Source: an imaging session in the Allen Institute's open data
# A drowsy quarter of an hour in which the eye drifted and different cortical cells answered the same pictures

This mouse was meant to lick for water whenever a picture changed. It missed all 336 chances. Instead it sat quietly, appeared to doze for about 16 minutes with its one filmed eye half shut, then roused and ran. The same eight pictures kept flashing throughout, so the same neurons can be followed into low arousal and out again.

Primary visual cortex did not go quiet during the doze. Its usual responders lost half their response, and other cells took up pictures they had been ignoring. The new pattern identified the pictures nearly as well as the old one. When the mouse roused, the old pattern came back. The next visual area seemed to change less, mostly keeping a less distinct version of its pattern. Part of the explanation is probably in the eye itself, which slid to a new resting position.

## The circuit and the hour

Primary visual cortex (V1) receives the retina's signals through the thalamus. Each of its excitatory neurons responds to particular features in a small patch of the scene, called its receptive field. A photograph therefore drives a small, characteristic set of cells. The lateromedial area (LM) is a main target of V1 and is generally found to pool over larger patches. Both areas are also shaped by local inhibition and by the chemical signals of arousal.

The Allen Institute imaged 166 excitatory cells in V1 and 88 in LM at the same time, in a head-fixed male mouse nearly seven months old and free to run on a disc. Both groups lay about 275 micrometres deep, roughly where layer 3 meets layer 4. The cells made GCaMP6f, a protein that brightens when they fire, and were sampled about 11 times a second. A response below means the percentage rise in brightness after a picture. Spikes inferred from that brightness serve as a second opinion.

For an hour, a photograph appeared for a quarter of a second every three quarters of a second. It repeated several times and was then replaced by another. Occasionally a flash was left out. These were not the pictures the mouse had been trained on, although it had seen them in three earlier sessions. Grey screens came before and after, and a 30-second film, shown ten times, ended the session.

The mouse's only water was five free drops in the first minute. Nearly all its recorded licks during the task, 265 of 272, came in one irregular bout around minutes 22 to 25, with so much jostling of the eye that it may have been grooming. From about minute 28 to minute 43 it was motionless. The lid dropped abruptly, and the open area of the eye shrank to 43% of the quiet waking value. The pupil narrowed to a median of 70% of its usual width, widening briefly about twice a minute. In the last 12 minutes the mouse ran more than half the time.

Head-fixed mice are known to fall asleep often, even with their eyes open (eLife 2020, PMC7758068). No brain waves were recorded here and the lowered lid could be a squint, so "drowsy" describes how the animal looked. All the measurements that follow come from this one mouse, this one spell and one small site in each area.

## 1. V1 recruited a different set of cells

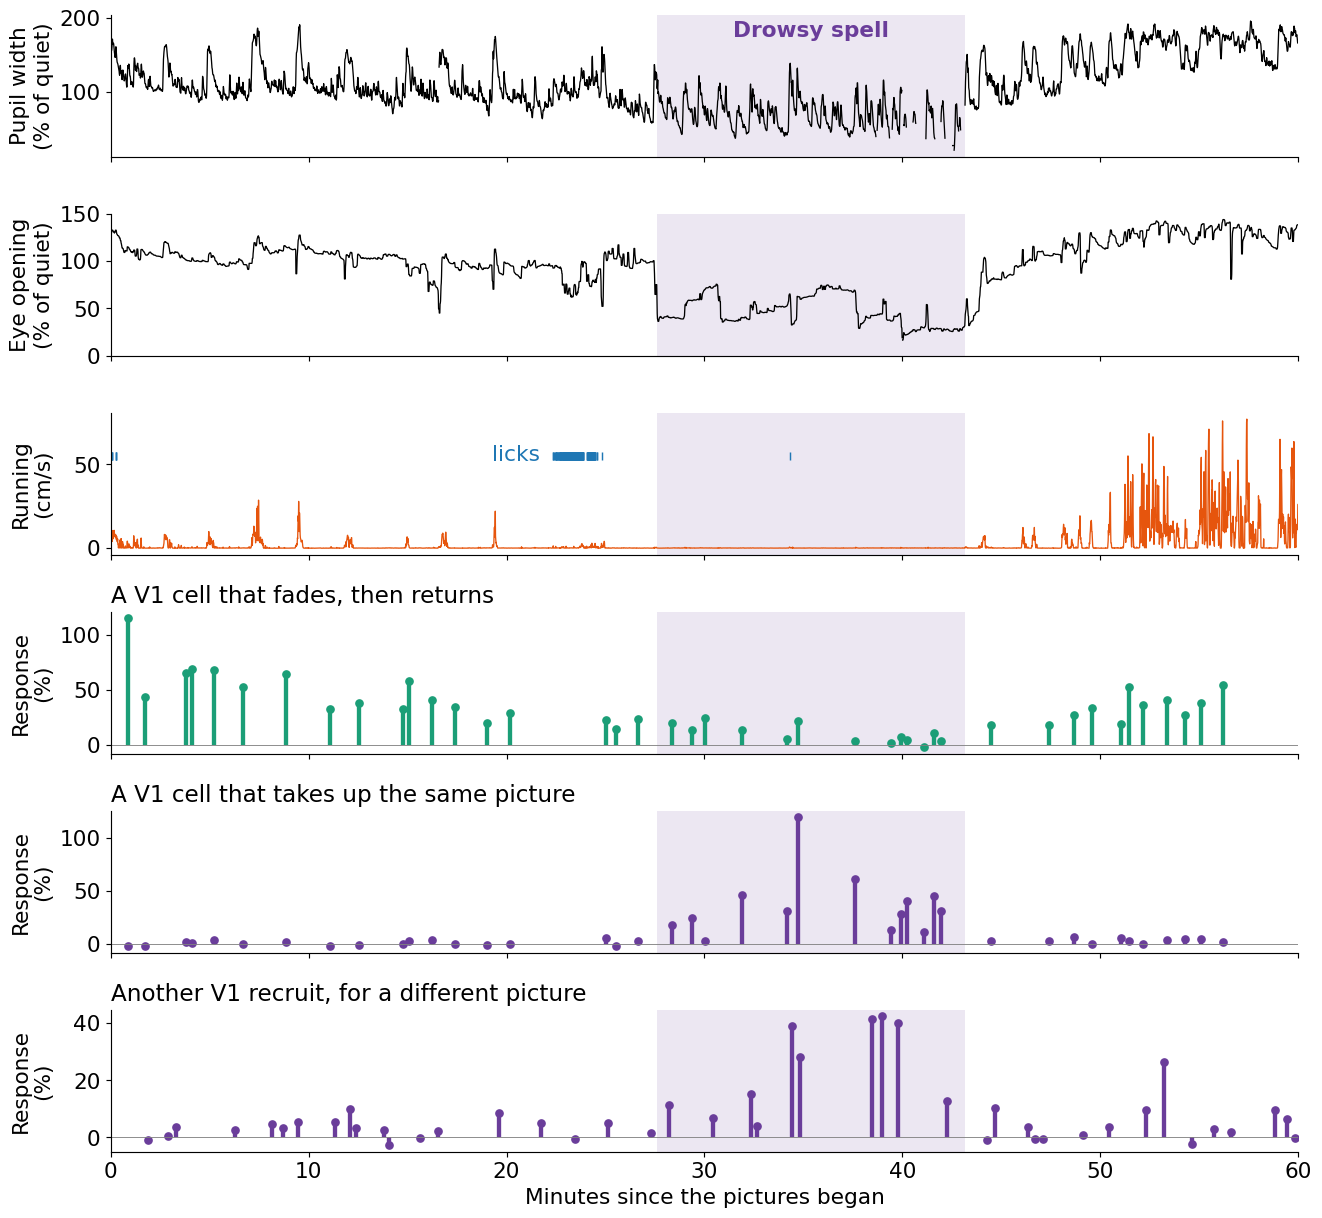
The upper traces show the mouse's state. The lower three show V1 cells, with each stem giving the average response to one run of a particular picture. The first cell, already declining, falls almost silent late in the spell and then recovers. The second responds to that same picture almost only during the spell.

The average V1 cell responded no less during drowsiness: 2.5% per flash, against 1.6% in quiet wakefulness. That average hides a large turnover. Call a cell a strong responder if it tells the pictures apart and its best one raises its brightness by more than 10%. V1 had 24 strong responders in quiet wakefulness and 35 in drowsiness. Only 10 belonged to both groups. The waking responders fell from 17% before the spell to 8% during it, and returned to 16% afterwards.

Twelve V1 cells, 7% of those imaged, were clear recruits. Each responded to one picture at least three times more strongly in drowsiness than in either quiet waking or running. Their mean response was 2% before the spell, 22% during it and 2% after. Shuffling which stretches counted as drowsy produced fewer than one such cell on average. Recruits picked from half the trials gave 18% against 2% in the other half. They were not all idle in waking: six gave more than 10% to some other picture, mostly during running.

These were selective visual responses. The recruits divided five different pictures among them, answered within 140 to 200 milliseconds, and gave only 2% to the other pictures. The mesh of fibres around them brightened by just 3%, so background glow does not account for them. A shift of focus is also unlikely. Their resting brightness changed by only about 2%, like that of their neighbours, and all twelve produced large bursts of activity at other times.

The likely basis is that many cortical cells receive picture-specific input that leaves them just short of firing. A modest change in that input, or in inhibition, would then alter which cells cross threshold.

## 2. V1's pattern changed, LM's mostly blurred, and both recovered

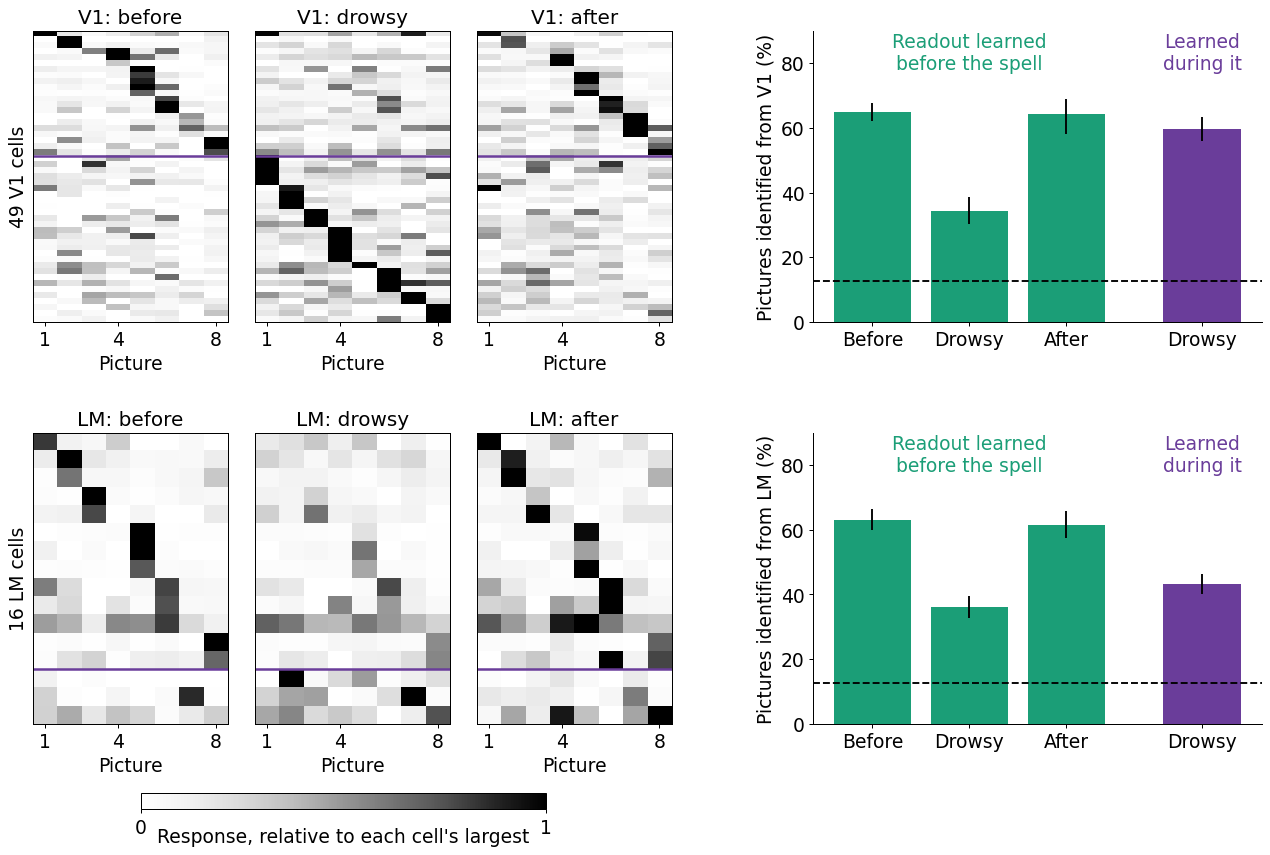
Each row on the left is a strong responder, and each column is a picture. Cells below the purple line responded more during the spell than before it. V1 has many such cells and LM has few. "After" includes only moments when the mouse was awake and still. The bars show how often a readout, a weighted vote of all the cells in an area, named the picture on a single flash it had not been trained on. The dashed line marks chance, 12.5%.

A readout learned from V1 before the spell was right 65% of the time. It fell to 34% during the spell and returned to 64% afterwards, with no relearning. Yet a readout learned from drowsy activity reached 60%. V1 still carried most of the information, distributed differently among its cells.

In LM the original readout followed a similar course, from 63% to 36% to 62%. Relearning helped much less, reaching only 43%. LM had at most one clear recruit, and seven of its nine drowsy strong responders were also strong in quiet waking. The contrast does not come from V1 having more cells. Cut down to 88 cells, V1 still gained about 19 percentage points from relearning, against LM's 7.

On a scale where 1 means identical once trial-to-trial noise is allowed for, V1's drowsy pattern matched its earlier one at only 0.39, while keeping its full strength. LM's matched at 0.74, but the differences between pictures shrank to 58% of their size. LM as a whole was no quieter, averaging 1.9% per flash against 1.6% in quiet waking. In inferred spikes its pattern kept over 80% of its strength, and the gap between the areas was smaller, 0.30 against 0.47, vanishing if the most active cells were given more weight. The change within V1 is therefore more certain than the difference between V1 and LM.

Outside the spell, preferences were stable. Across waking periods about 35 minutes apart, the patterns matched at 0.87 in V1 and 0.92 in LM. Twenty of 24 strong V1 responders kept their favourite picture, as did 12 of 14 in LM. During the spell only 11 of those 24 V1 cells had kept it.

This quick return argues against rewiring, fading of the indicator or slow drift of the microscope. The connections that set each cell's preference probably stayed intact while the conditions of their use changed. Other work shows that changes in behaviour can pass for drift in visual coding (Sadeh and Clopath, eLife 2022). Here the change undid itself within the hour.

## 3. The resting eye probably explains part of the swap

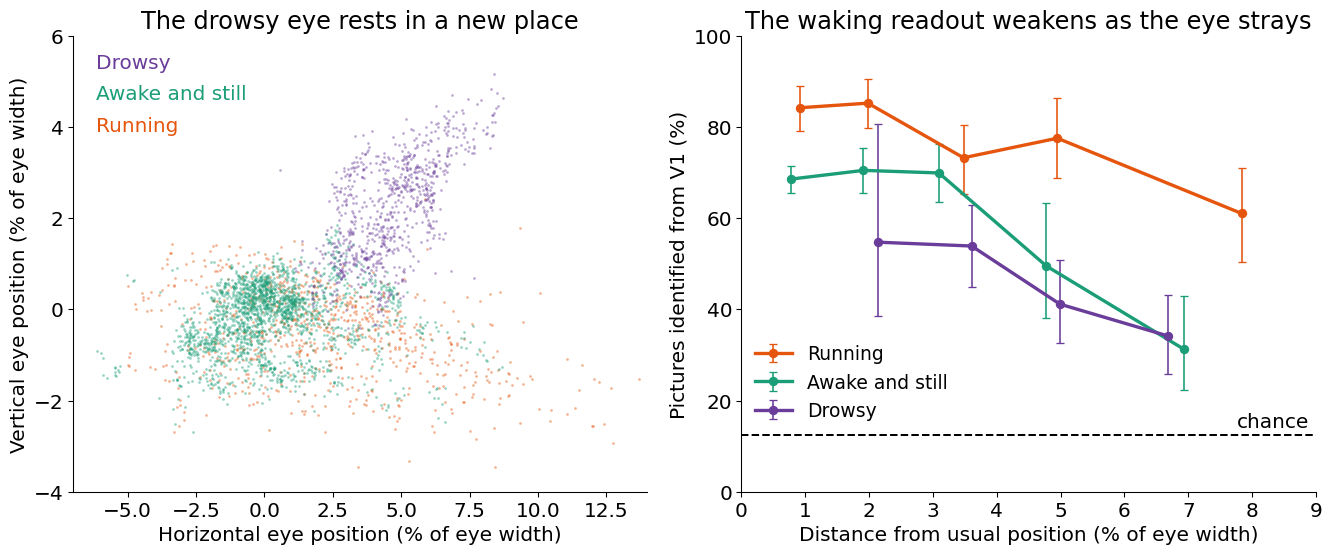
It would be tempting to conclude that the drowsy cortex has a code of its own. But the drowsy eye pointed somewhere else. The pupil's centre moved obliquely, by a median of 5% of the eye's width. The waking eye moved mainly sideways, and on 72% of the drowsy flashes where it could be tracked, the eye lay beyond almost the whole vertical range seen in waking. A displaced eye puts a different piece of each photograph in every receptive field.

Several observations support that explanation. Within the spell, the waking readout of V1 fell from 54% at moderate displacements to 34% at the largest. Displacement also mattered when the mouse was awake and still, lowering accuracy from 69% to 50% at the distance typical of the spell. And the recruits responded twice as strongly at eye positions unique to the spell as at positions also visited in waking, 27% against 14%.

Other observations suggest that position is not everything. At those shared positions the recruits gave only 3% while the mouse was awake, although that comparison rests on a few runs of each picture. During running, mainly sideways displacements as large as the spell's left the readout 78% correct. Also, each cell's sensitivity to eye position in waking predicted its drowsy change only weakly, with correlations below 0.2.

The causes cannot be fully separated, because the eye strayed furthest when the pupil was smallest. Arousal is known to alter even the retina's output (Neuron 2020, PMC7427318), and narrow lids and a small pupil cut the light reaching the retina. In the spell's last three minutes, with the eye only a quarter open, the original readout was near chance. A half-shut lid alone seemed to matter little. For about 40 seconds after the mouse roused, the lid stayed low but the eye was back in place, and that readout already scored 60%.

My best guess is that a shifted, dimmer image selected new V1 cells, while low arousal made LM's responses less distinct. Larger receptive fields would help LM keep its preferences under such a shift. One result counts against this last step: in the still, waking mouse, large displacements cut LM's readout from 67% to 54%, a loss not reliably smaller than V1's.

## 4. Running strengthened the late part of the response

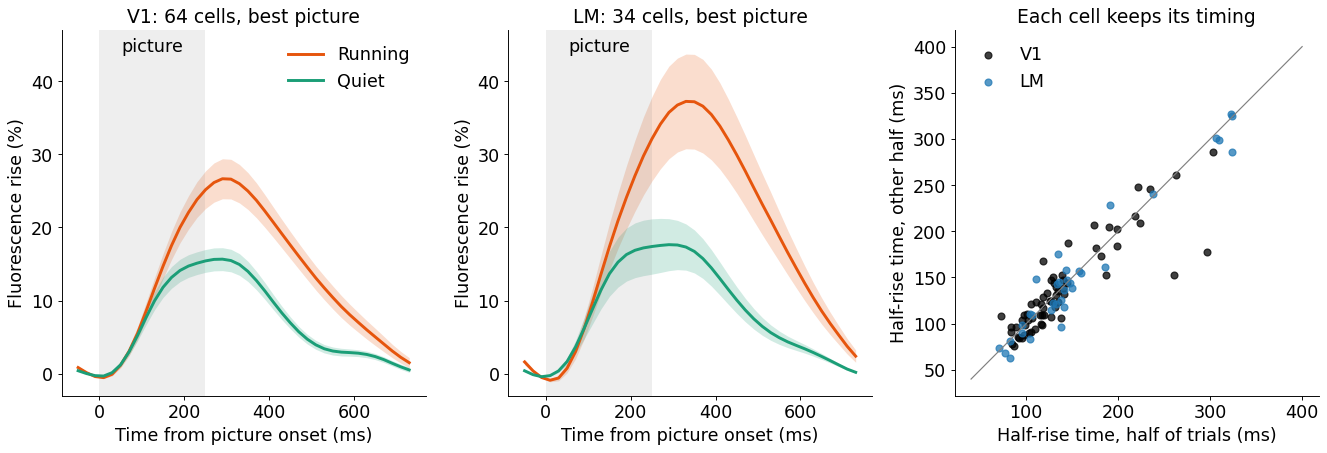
High arousal was not the mirror image of drowsiness. Running left preferences largely in place, with the patterns matching quiet waking at 0.85 in V1 and 0.80 in LM. It made the responses bigger. Strong responders rose from 24 to 52 in V1 and from 14 to 31 in LM. A readout learned in quiet waking actually worked better during running, improving from 66% to 74% in V1 and from 63% to 70% in LM.

The first two panels show when the extra activity arrived, in 98 cells with clear waking responses. For the first 150 milliseconds or so, the running and quiet responses rose together. The quiet response then levelled off while the running response kept climbing. Between 250 and 440 milliseconds it was 1.8 times larger in V1 and 2.2 times larger in LM.

Lingering fluorescence from the previous flash hides some early gain. Allowing for it, running raised the early response about 1.5-fold in both areas, and the late response 2.4-fold in V1 and 3.2-fold in LM. The late phase gained more on either measure.

The short running bouts early in the hour also doubled the late response, so elapsed time is not the cause. A wide pupil alone was not enough in V1. When the mouse stood still with its pupil a third wider than usual, the late response was no larger there, and 1.2 to 1.4 times larger in LM.

Recordings of spikes have shown that locomotion shifts V1 neurons from brief to sustained firing (Nature Communications 2024, PMC11289260). This session fits that result and shows it at least as strongly in LM. A plausible mechanism is that running weakens the delayed inhibition that normally cuts a response short. Inhibitory cells were not recorded here.

## 5. Each cell responded with a dependable delay

The third panel shows that each cell had its own timing, averaged over many flashes. The median cell reached half its peak 129 milliseconds after its best picture appeared, and the middle 80% of cells spanned 90 to 237 milliseconds. These times include the indicator's delay. The order was highly repeatable between separate halves of the trials, with a rank correlation of 0.91 and a typical discrepancy of 11 milliseconds.

Among cells that responded in both states, the order largely survived running (0.70, 59 cells) and drowsiness (0.76, 29 cells). Drowsiness delayed those cells by only 10 to 20 milliseconds.

V1 did not clearly lead LM. Their medians were 125 and 138 milliseconds, a difference small beside the spread within each area. A handful of cells, nearly all in LM, reached half their peak only after 280 milliseconds, when the picture had already gone. They may be responding to its disappearance. Timing that persists across states probably reflects each cell's particular mixture of fast and slow inputs, more than the area in which it sits.

## 6. Both areas registered changes that the mouse ignored

The first flash of a new picture evoked more activity than its later repeats, even though the mouse earned no reward for any change. In V1 the ratio was 2.3 in quiet waking, 1.6 during running and 1.7 in drowsiness. In LM it was 1.7, 2.1 and 1.5. Most of the excess was gone by the second flash. Inferred spikes gave mostly smaller ratios, 1.2 to 1.8, but confirmed the enhancement in every case except drowsy LM, where the ratio was 1.1 and indistinguishable from no effect.

This signal therefore needs neither a lick nor a reward, and in V1 it needs little alertness. Adaptation is the simplest explanation. Repetition weakens the inputs carrying one picture, and a new picture arrives through rested ones. The mouse's failure to respond cannot be blamed on V1 failing to distinguish the pictures.

The 183 omitted flashes produced no population burst. At most five of 254 cells brightened reliably during the gap, and none did so in inferred spikes. Earlier work with this task likewise found little omission activity in excitatory cells, in contrast to one class of inhibitory cell, which ramps up when a familiar picture is left out (eLife 2020, PMC7043888).

## 7. Few cells responded to nothing

Most cells, 154 of 254, never became strong responders to the photographs in any state. Yet 49 of these followed the film reliably, with a correlation above 0.2 between repeats. That is 32%, not far below the 40% found among the strong responders. How well a cell answered the photographs said little about how reliably it would follow the film (rank correlation 0.13). The mouse ran through most of the film, which probably helped.

Weak responses were widespread. Judged by inferred spikes, 188 cells showed some picture preference in at least one state, and another 48 responded only to the film. Just 18 cells, 7%, did neither, a share that rises to about a fifth if the smallest firing events are ignored. Those 18 were not inactive: they produced about 1.8 detectable events a minute, against 2.8 for the rest. Cells that never fire tend to be missed by this kind of imaging, so the true unresponsive share may be larger.

Most of the apparent silence in this circuit probably reflects how little of the visual world eight photographs contain. The drowsy recruits make the same point. Judged only on their waking responses, most would have seemed indifferent to pictures that, for a quarter of an hour, drove them strongly.

